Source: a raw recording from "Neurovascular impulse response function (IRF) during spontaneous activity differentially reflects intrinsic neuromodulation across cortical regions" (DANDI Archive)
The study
The authors use widefield imaging of dorsal cortex in awake, head-fixed mice to compare spontaneous population calcium activity, release of norepinephrine or acetylcholine, and haemoglobin changes, while pupil, whisking and body movement track arousal. Other recordings use a mutant control sensor or noradrenergic receptor blockade.

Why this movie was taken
It is one of many resting-state recordings, not chosen for what it shows, so it may be uneventful. No stimulus or drug is reported for it. The female Thy1-jRGECO1a mouse has an implanted cannula and a window over one hemisphere, anterior up (the picture may be mirrored). Left: neuronal calcium (jRGECO1a). Middle: norepinephrine (GRAB-NE). Right: total haemoglobin, i.e. blood volume. Brighter means above, darker below, each pixel's clip median, so steady differences between places are removed. Single cells are not resolved. The 54 s excerpt has 181 frames, 0.3 s apart; alternate middle and right frames are interpolated. Fluorescence was corrected for haemoglobin absorption, but vessel artefacts can remain; motion and bleaching were not corrected. Pupil diameter is 20-22% of eye diameter in the first 10 s and mostly 13-17% after 18 s. No spatial scale is given.

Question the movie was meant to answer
How do spontaneous calcium activity and norepinephrine relate to blood-volume changes across cortex, and does this relation depend on arousal?

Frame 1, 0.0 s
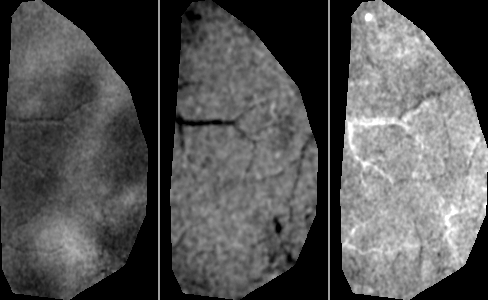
Beneath this window, pyramidal neurons, noradrenergic axons and blood vessels share one hemisphere of dorsal cortex. jRGECO1a follows calcium in Thy1-expressing, mainly excitatory neurons, pooled over many cells and their processes. GRAB-NE reports extracellular norepinephrine, which in cortex comes from locus coeruleus axons. Total haemoglobin rises when arteries, arterioles and the downstream bed hold more blood. From other work, local activity dilates arterioles with a lag of about a second, whereas norepinephrine can constrict them, and locus coeruleus firing rises with arousal. The recording tests how these two influences combine as the mouse moves spontaneously between states; the larger early pupil suggests it starts relatively aroused.

Population activity is already regionally divided: calcium is high in a posterior patch, probably visual cortex, and moderately raised in an oblique band and a posterolateral spot, while medial and far-lateral cortex is low. Norepinephrine is much more even, without a matching patch, as expected from a diffuse projection. Blood volume is modestly above its median across much of the tissue and highest along branching surface vessels. The same medial trunk is dark in GRAB-NE, most likely residual haemoglobin absorption rather than local loss of transmitter. One frame cannot show whether blood volume follows earlier activity.

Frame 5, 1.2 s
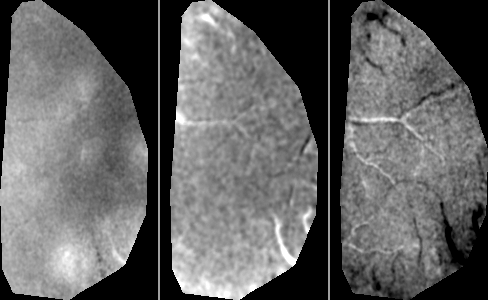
Calcium activity moves through cortical regions within about a second. It rises first in a lateral patch, probably somatosensory cortex, with an anteromedial patch, probably motor cortex, strengthening alongside it. Both then fade as activity rises across medial and posterior cortex, and a compact posterior focus remains, probably visual. Excitatory populations are likely being recruited through long-range connections; whisking or body movement could drive the sensorimotor phase.

Norepinephrine starts to look higher after 0.6 s, most clearly toward the posterior edge, while tissue blood volume falls slightly there. Locus coeruleus release followed by constriction could explain this, but the two signals change almost together, sooner than arterioles would be expected to respond. Posterolateral vessels also flip to opposite signs in the two signals, suggesting brain movement or imperfect haemoglobin correction. The medial trunk becomes bright in GRAB-NE while blood volume there stays high, so residual absorption alone no longer explains its earlier darkness.

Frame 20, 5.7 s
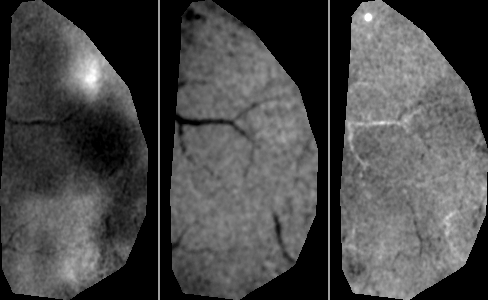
Excitatory activity keeps switching between cortical regions within about a second instead of settling into one pattern. Calcium peaks in the posterior, probably visual, focus between 1.2 and 2.4 s and medially at 2.7 s. By 4.2-4.5 s a large lateral patch, probably barrel somatosensory cortex, is active alongside a posteromedial strip. It shrinks by 4.8 s, and by 5.7 s that cortex is the quietest region while an anterolateral focus is high. Recurrent excitation followed by inhibition probably shapes this reversal; whisking is possible but not shown here.

Blood volume follows locally. Posterior cortex stands about 0.5 µM above the rest of the hemisphere at 2.4 s, and lateral cortex, though still low in absolute terms at 5.4 s, has risen about 0.6 µM relative to its surroundings since 4.2 s. Both lags of about a second suit activity-driven dilation.

The posterior emphasis of the GRAB-NE rise is gone by 1.8 s, but the signal is raised across the whole hemisphere at 1.8 s and again from 3.0 to 3.6 s, reaching about 1.2% above median, with a return to median at 2.4 s and by 4.2 s. Locus coeruleus release with the larger pupil could contribute, but interruptions this short suit movement or residual haemoglobin absorption better. A mottled round GRAB-NE patch that appears at 4.8 s outlasts the lateral calcium, so a local optical or sensor difference is as plausible as release.

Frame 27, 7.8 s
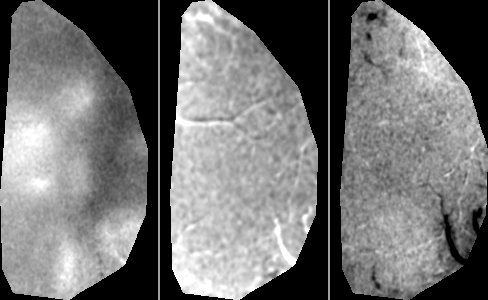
Anterolateral cortex shows the excerpt's clearest sequence resembling neurovascular coupling so far. Its excitatory neurons are active from 5.4 to 6.6 s, and blood volume there climbs to about 1.2 µM above the hemisphere mean by 6.6 s. The excess holds through 7.2 and 7.8 s (1.2-1.3 µM), more than a second after the neurons fall quiet, even though the absolute level drops with the rest of the hemisphere at 7.8 s. That lag and persistence suit arteriolar dilation driven by local activity, though one pairing cannot prove it.

The network then changes state. Activity along the lateral margin at 6.3-6.6 s gives way to a quiet moment at 7.2 s, and calcium climbs broadly by 7.5 s, strongest medially at 7.8 s. Norepinephrine signal, below its median from 6.0 s and lowest at 7.2 s, rises across nearly the whole hemisphere over the same 0.6 s, consistent with a locus coeruleus burst, perhaps accompanying movement. However, vessels reverse sign or show paired edges, so brain displacement probably contributes; a rise lasting seconds would favour release. A mottled GRAB-NE dip in lateral cortex at 7.2 s is similarly doubtful. Any constriction cannot yet be judged, because the darkened posterolateral vessels may simply have shifted.

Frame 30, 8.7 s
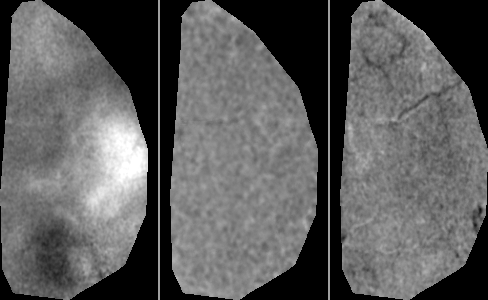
The broad rise in norepinephrine signal is over by 8.4 s, when GRAB-NE sits slightly below its median across the hemisphere; its intermediate level at 8.1 s is interpolated. Such a rapid fall is hard to reconcile with transmitter clearance and sensor unbinding, which usually take a second or more. The posterolateral vessels lose most of their opposite-sign contrast at the same time, so brief brain displacement or residual haemoglobin absorption now explains the 7.8 s rise better than a locus coeruleus burst, and the vessels' darkening is not evidence of constriction.

Excitatory activity, meanwhile, shifts from medial to lateral cortex. Calcium shrinks to a compact medial spot at 8.1 s, appears centrally at 8.4 s, and by 8.7 s is strong across lateral, probably barrel somatosensory, cortex. Posterior, probably visual, cortex turns quiet, perhaps through withdrawn drive or inhibition. Medial blood volume, near its median in absolute terms, has moved from about 0.2 µM below the hemisphere mean at 7.8 s to slightly above it by 8.4-8.7 s, a small shift in the direction coupling predicts. Lateral cortex is slightly low, but it is too early to show a response to its new activity.

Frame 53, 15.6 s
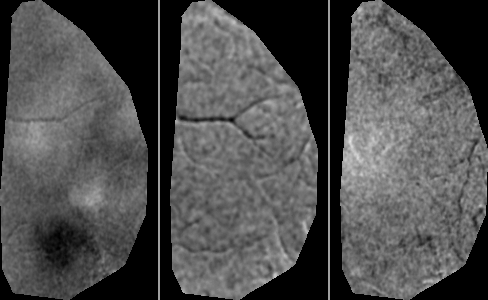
Medial cortex now gives the strongest neurovascular pairing so far. Its excitatory neurons are highly active from 12.9 to 14.1 s, peaking at 13.8 s, and blood volume over nearly the same territory stands 1.4 µM above the hemisphere mean at 14.4-15.0 s, then weaker at 15.6 s, which suits activity-driven arteriolar dilation. Lateral cortex repeats the sequence twice: firing at 9.6-10.8 s is followed by a 0.5 µM local excess at 10.8-11.4 s, and firing at 12.3-12.9 s by a 0.8 µM excess at 13.2-13.8 s, when its neurons are already quiet, perhaps from inhibition or withdrawn input.

Norepinephrine signal does not hold a plateau. It is raised at 13.2 s, mainly along the medial, anterior and posterior margins, back near its median at 13.8 s, about 1.1% above it at 15.0 s and slightly below it at 15.6 s. A run of release is possible, but steps this fast, with paired vessel changes, again implicate movement or residual haemoglobin absorption. Blood volume is broadly low at 13.2 s, yet such a rapid reversal cannot be attributed confidently to constriction. The mottled lateral GRAB-NE patch dips most at 13.8 s, where local calcium is not low but blood volume is raised, so incomplete haemoglobin correction fits it better than local release.

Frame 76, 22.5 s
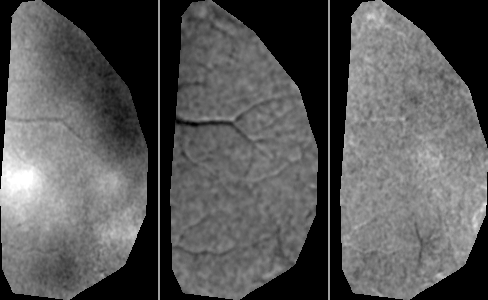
The norepinephrine signal drifts, on average, from above to slightly below its median as the pupil record shifts smaller, which fits reduced locus coeruleus drive but is not a clean step. GRAB-NE is high at 16.8 s, near median at 17.4 s, raised at 18.0 s, just below median at 18.6 s and raised, mainly along the cortical margins, at 19.2 s. It then stays low except for a brief rise at 21.6 s. These reversals within 0.6 s are too fast for release and clearance alone. Blood volume does not show simple relief from constriction: it is lowest at 20.4 s, when norepinephrine signal has already fallen, and only mildly raised by 21.6 s. Posterolateral vessels mirror each other in the two signals, so movement or imperfect correction contributes.

Excitatory populations now form strong, separate foci beside deeply quiet cortex. A central-lateral focus at 20.1 s enlarges by 21.3-21.6 s and is strongest at 22.2 s, while blood volume over it moves from about 0.5 µM below the hemisphere mean at 21.0 s to 0.2 µM above it at 22.2 s, supporting activity-driven dilation on a smaller scale. A medial focus is intense at 22.5 s, without a matching blood-volume rise yet. The mottled lateral GRAB-NE patch brightens at 18.0 s over cortex with low calcium, so it does not track local firing.

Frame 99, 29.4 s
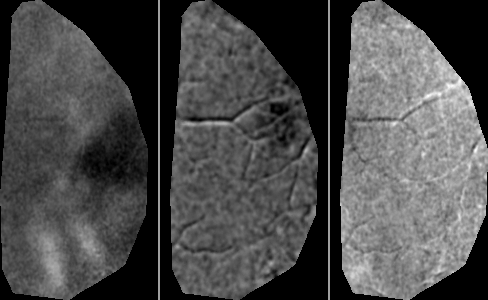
Posterior, probably visual, cortex gives an inverse test of neurovascular coupling. Its excitatory neurons are quiet by 23.1 s and deeply so from 24.3 to 26.4 s, apart from brief partial recoveries, and blood volume over much the same patch is about 0.7 µM below the hemisphere mean at 25.8-26.4 s, as arterioles losing activity-driven dilation would predict. The intense but brief medial focus of 22.5 s leaves only a faint local excess, about 0.3 µM, at 23.4-24.0 s.

Lateral, probably barrel, cortex fires strongly from 27.6 to 28.2 s and is deeply quiet from 28.5 s, probably through inhibition. At 28.8 s, while the rest of the hemisphere is low, blood volume over that cortex stands about 1 µM above the mean, a clear local response; it has merged into a broad mild rise by 29.4 s, when two posterior strips are active.

Norepinephrine signal is mildly raised at 23.4-24.6 s, so the earlier fall was not a lasting step to low tone. It dips at 25.8 and 28.2 s, rises almost 1% at 28.8 s and falls as far below median at 29.4 s. Blood volume is low at the 28.8 s rise, as constriction would predict, but the speed and mirrored vessels implicate movement or imperfect correction. The lateral GRAB-NE dip at 29.4 s is probably contamination too.

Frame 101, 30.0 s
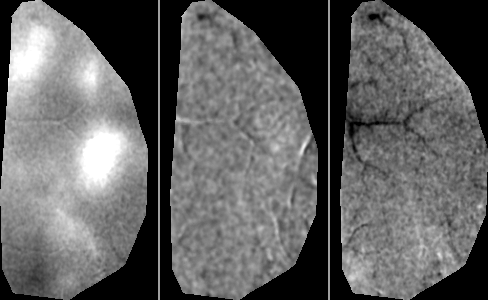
Excitatory populations swing from local silence to strong firing within 0.6 s. At 29.7 s, anterior-central cortex goes deeply quiet while activity builds at the posterior edge of the previously silent lateral cortex. By 30.0 s the lateral, probably barrel, focus is intense, joined by anteromedial (probably motor) and anterolateral foci, as posteromedial cortex falls quiet. Recovery from inhibition plus long-range sensorimotor excitation probably drives this; with the smaller pupil, it resembles the slow, synchronized fluctuations known from quiet wakefulness, though whisking could also recruit these areas.

Norepinephrine returns close to its median without a broad surge, so this recruitment needs no noradrenergic burst within the interval. The lateral GRAB-NE patch turns from dark to faintly bright; calcium there rises and blood volume falls at the same moment, so this step cannot say whether activity-linked fluorescence or incomplete haemoglobin correction drives it.

Blood volume falls broadly, most along the medial trunk and its branches. This cannot yet be a response to the new firing, and the speed and opposite-sign trunk in GRAB-NE make constriction uncertain. Coupling would predict a lateral rise about a second from now.

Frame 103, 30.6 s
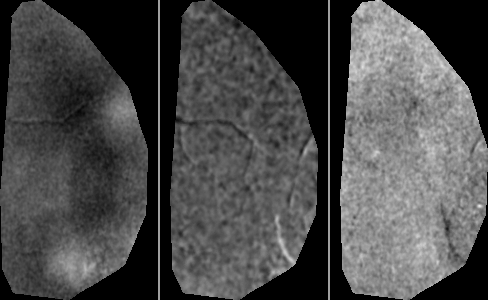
Excitatory populations that fired together at 30.0 s fall silent almost at once. By 30.3 s the lateral, probably barrel, and anterolateral foci are gone, and only a faint anteromedial remnant persists beside weaker central and posterior activity. By 30.6 s calcium is low over most of the hemisphere, deepest in lateral and anterior-central cortex, with mild foci at the anterolateral margin and posteriorly. In Thy1-jRGECO1a visual cortex the indicator loses half its response in about 0.11-0.18 s (PMC6181368), so a collapse within one 0.3 s step is compatible with its decay and suggests that firing stopped abruptly, soon after 30.0 s, probably through recruited inhibition or a synchronized down-state.

Norepinephrine signal falls below its median as blood volume rises over much of the hemisphere and the medial trunk's deficit disappears. The 30.0 s dip was therefore not sustained constriction. The rise is not centred on the lateral burst, and 0.6 s is too early to judge coupling. Rapid opposite swings with mirrored vessels suggest movement, or breathing or heartbeat sampled too slowly, more than transmitter release and clearance.

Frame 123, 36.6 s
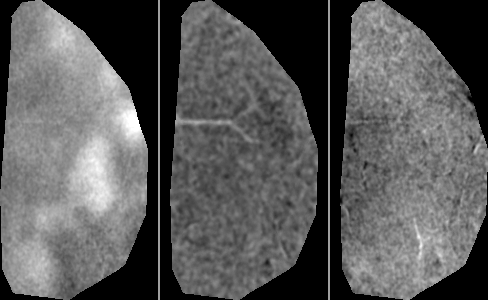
Posterior cortex fires in separate bursts rather than one long episode. Its probably visual neurons are deeply quiet at 31.2 s, active at 33.3 s, intense at 34.5 s, mildly quiet at 35.4 s, most intense at 35.7 s and silent again at 36.0-36.3 s. Medial cortex is broadly active at 31.5 s. Lateral, probably barrel, cortex is active at 33.6 and 34.5-35.4 s, quiet at 35.7-36.3 s, then fires strongly with an anterolateral focus by 36.6 s. Long-range excitation and local inhibition probably shape this handover.

Blood volume rises across the hemisphere at 34.8 s, so little of it is specifically posterior. At 36.6 s, however, posterior cortex stands about 0.4 µM above the hemisphere mean, 0.9 s after its strongest burst, as coupling would predict. The response expected after the single-frame lateral burst of 30.0 s is weak: about 0.3 µM above the mean at 31.2 s, inside a hemisphere-wide rise. A brief burst may recruit less dilation than the longer one at 27.6-28.2 s.

Norepinephrine signal lies mostly below its median from 33.6 to 36.6 s, fitting the smaller pupil, although it returns to or just above it at 34.8 and 36.0 s. Medial blood volume is still low at 36.6 s, so relief from constriction cannot explain everything.

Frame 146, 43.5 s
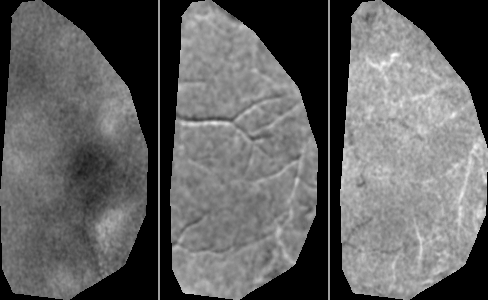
Norepinephrine signal climbs from its low: it is lowest at 39.0 s, positive by 39.6 s, and apart from a dip at 42.0 s stays above median, reaching about 1.2% at 42.6-43.2 s before easing at 43.5 s. This longer run fits locus coeruleus release better than the 7.8 s transient, but it is strongest along the medial, anterior and posterior margins. A posterolateral vessel darkens in haemoglobin and brightens in GRAB-NE at 40.2, 41.4 and 42.6-43.2 s, together with those margins, so movement or incomplete haemoglobin correction shares in it. Blood volume falls broadly at 40.2 s but rises strongly at 40.8 s, so sustained constriction is not shown. The lateral GRAB-NE patch darkens at 39.0 and 40.8 s, when blood volume is high and calcium there is not low, as incomplete correction would predict.

Posterior, probably visual, neurons are deeply quiet at 37.2-37.8 s, probably through inhibition or withdrawn input, and blood volume there is 0.8 µM below the hemisphere mean at 38.4 s and still 0.4 µM below at 39.0 s: the inverse coupling of 25.8 s repeats beneath a broad rise. Medial excitation at 40.2 s, and more strongly at 41.4 s, gives way to lateral and anteromedial firing at 42.3 s. Medial blood volume responds little; lateral cortex moves to about 0.4 µM above the mean at 42.6-43.2 s, then its neurons are quiet at 43.5 s.

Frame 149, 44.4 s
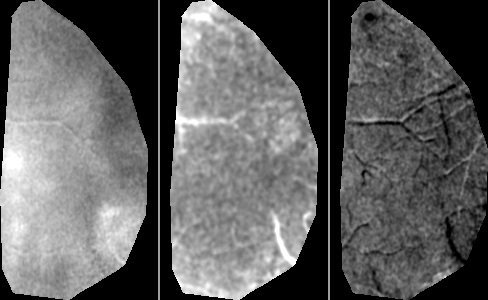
Excitatory activity passes from lateral to medial cortex in under a second. Lateral, probably barrel, neurons rebound strongly from silence at 43.8 s, leave a compact focus at 44.1 s, and by 44.4 s firing is broad and strongest medially, with posterolateral cortex still active and the anterolateral margin quiet. Long-range recruitment during movement or brief arousal could explain this: medial activation also accompanied the norepinephrine rises at 7.8, 13.2 and 40.2 s.

Norepinephrine signal drops below its median at 43.8 s, ending the earlier elevation, then rises by 44.4 s, most along the cortical margins, as blood volume falls about 1 µM below median. The medial trunk's paired edges indicate brain displacement. The posterolateral vessel darkens in haemoglobin and brightens in GRAB-NE as it did at 1.2, 7.8, 13.2, 19.2 and 40.2 s. A darkening that recurs with, rather than after, each marginal GRAB-NE rise suits movement or incomplete haemoglobin correction better than norepinephrine-driven narrowing. The mottled GRAB-NE patch brightens faintly over low-calcium anterolateral cortex as blood volume falls, again apart from local firing.

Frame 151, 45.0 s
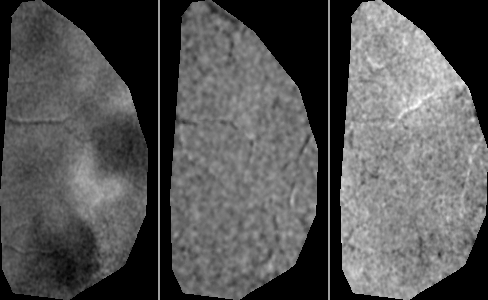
Excitatory activity breaks from one broad medial episode into separate foci. By 44.7 s medial calcium has shrunk to weak patches while lateral and posterolateral neurons and a small posterior focus are active around a quiet central band. By 45.0 s the pattern inverts: part of that band fires as a central-lateral focus, while the cortex just anterolateral to it and the posterior, probably visual, cortex are deeply quiet. Local inhibition or withdrawn input probably ends each focus as long-range excitation recruits the next.

GRAB-NE falls to near its median by 45.0 s (44.7 s is interpolated), too fast for a clear release episode. Blood volume rises broadly, most in anterolateral and anterior-central cortex, about 0.6 µM above the hemisphere mean. Anterolateral neurons fired at 43.8-44.1 s, so this excess arrives with about the lag seen in earlier local responses, whereas the medial focus of 44.4 s is too recent to judge. The posterolateral vessel loses its dark line and an anterolateral branch turns bright; a reversal this quick fits arterial pulsation sampled too slowly, or movement, better than norepinephrine-driven constriction.

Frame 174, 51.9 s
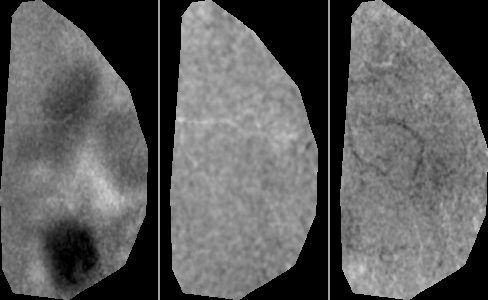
Posterior, probably visual, cortex completes a full cycle. Its excitatory neurons are moderately active at 45.3-45.9 s, silent at 46.2-46.5 s, fire in strong bursts from 47.1 to 48.6 s, keep a focus through 50.1 s, fade by 50.7 s and are deeply silent at 51.9 s, probably through inhibition or withdrawn input. Blood volume follows: posterior cortex exceeds the hemisphere mean from 48.6 s and holds 0.5-0.6 µM above it from 49.2 to 51.0 s, with posterior branches standing out even during the hemisphere-wide rise. This is a clear case of dilation outlasting sustained local activity. The anterolateral edge is silent at 47.4-47.7 s, and a focus at its posterior end fires intensely at 49.5 s.

The excerpt's largest blood-volume rise so far, about 1.4 µM above median at 50.4 s, coincides with a GRAB-NE fall from 1.2% above to 1.4% below median within 0.6 s. GRAB-NE recovers by 51.6 s and is mildly raised at 51.9 s. Relief from constriction would fit the direction, but transmitter clearance should be slower and dilation should lag it, and paired vessel edges at 46.2 and 47.4 s show movement. The mottled lateral GRAB-NE patch darkens most at this blood-volume peak, over cortex with little calcium change; its recurring form suggests a fixed local optical or expression difference with incomplete haemoglobin correction, rather than release.

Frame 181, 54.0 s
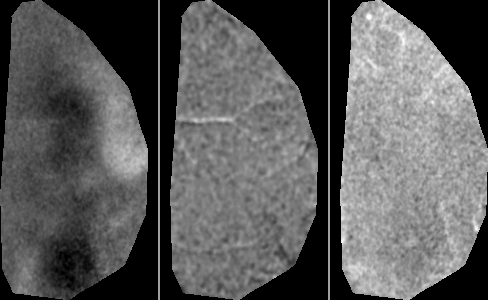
Posterior, probably visual, cortex supplies a further inverse test of neurovascular coupling. Its excitatory neurons stay largely silent from 51.9 to 54.0 s, and as blood volume rises elsewhere at 53.4-54.0 s this region stays about 0.5 µM behind, as expected where activity-driven dilation is missing. Elsewhere firing moves quickly: medial cortex is broadly active at 52.8 s, anterior-central and lateral (probably barrel) foci fire at 53.7 s, and by 54.0 s activity has moved to the previously quiet lateral margin, probably through inhibition behind newly recruited areas.

Norepinephrine is modestly raised through 52.8 s, when medial cortex is active and blood volume low, then GRAB-NE falls below its median by 53.4 s as blood volume rises. Constriction and relief fit the direction, but transmitter clearance should be slower. The medial trunk also flips sign in GRAB-NE, so residual absorption or movement probably contributes.

Overall, local coupling with a lag of about a second runs through the excerpt beneath hemisphere-wide swings; this excerpt cannot establish its dependence on arousal.

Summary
Excitatory neurons, norepinephrine from locus coeruleus axons and blood vessels interact across dorsal cortex on different spatial scales. Calcium activity is regional and brief: foci in lateral (probably barrel), medial, anterior and posterior (probably visual) cortex replace one another, often within a second. Lateral cortex fires strongly at 27.6-28.2 s; lateral, anteromedial and anterolateral foci fire together at 30.0 s and are silent by 30.6 s; posterior cortex bursts at 34.5, 35.7 and 47.1-50.1 s and is largely silent at 51.9-54.0 s. Recurrent excitation and inhibition probably shape these switches. Blood volume combines local responses, which follow calcium by about a second, with hemisphere-wide swings. GRAB-NE varies more uniformly. Averaged over a few seconds it is highest near 2-4, 14-18 and 41-44 s and low at 28-39 s, but these undulations are no larger than its scattered sample-to-sample changes would produce, so none is secure release. Paired vessel edges show that brain movement contributes.

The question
Partly. Once the hemisphere-wide part is removed, local blood volume follows local calcium throughout the clip, best at 0.9-1.2 s (mean correlation 0.34; near zero without lag). Clear cases are anterolateral (5.4-7.8 s), medial (12.9-15.0 s), lateral (27.6-28.8 s) and posterior (47.1-51.0 s); silent posterior cortex shows the inverse at 25.8-26.4, 38.4 and 53.4 s. Local and global components are also known from other work (PMC4922613). Norepinephrine signal and blood volume move oppositely across the hemisphere (correlation -0.34 without lag), as constriction and relief predict. But a clip with a mutant sensor that should not respond to norepinephrine shows a similar opposition (-0.25) and similar swing size (SD 0.55% against 0.64%), and haemoglobin absorption can supply much of a GRAB response (PMC12119086), so this relation is not evidence of constriction here. Arousal dependence is not answered: local coupling is similar with the larger early and smaller later pupil (0.35 and 0.33 at 1.2 s), but the pupil range is narrow and this is one short clip.

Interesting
1. The local vascular response differs with burst length. Lateral firing over 27.6-28.2 s is followed by about 1 µM of excess blood volume, the single-frame burst of 30.0 s by about 0.3 µM; medial firing over 12.9-14.1 s is followed by 1.4 µM, the brief peak at 41.4 s by about 0.2 µM. Dilation may integrate activity over about a second. Confidence is moderate, from few events. Fitting blood volume to burst duration over full sessions, then driving excitatory cells for graded times, would test it.

2. Separated foci fire together at 30.0 s and collapse within 0.3-0.6 s, at a small pupil. Thy1-jRGECO1a decays by half in about 0.11-0.18 s (PMC6181368), so firing probably stopped abruptly; a shared down-state or recruited inhibition could end it. Hemisphere-wide falls as fast end other episodes at 15.3, 18.0 and 44.7 s. I am fairly confident of the collapse, but not of its cause. Multi-site electrophysiology with interneuron recording, plus whisker tracking, would distinguish these.

3. Medial calcium rises with GRAB-NE (correlation 0.59; for example 7.8, 40.2 and 44.4 s). Movement-related input could drive both, and hemisphere calcium does rise with recorded whisking and body movement (0.49 and 0.48 over 2 s averages). Confidence is low, because the match is stronger with GRAB-NE at the cortical margins (0.71) than in the interior (0.46), as shared movement artefact would predict. Aligning signals to movement, with the mutant sensor as control, and then silencing locus coeruleus would test it.

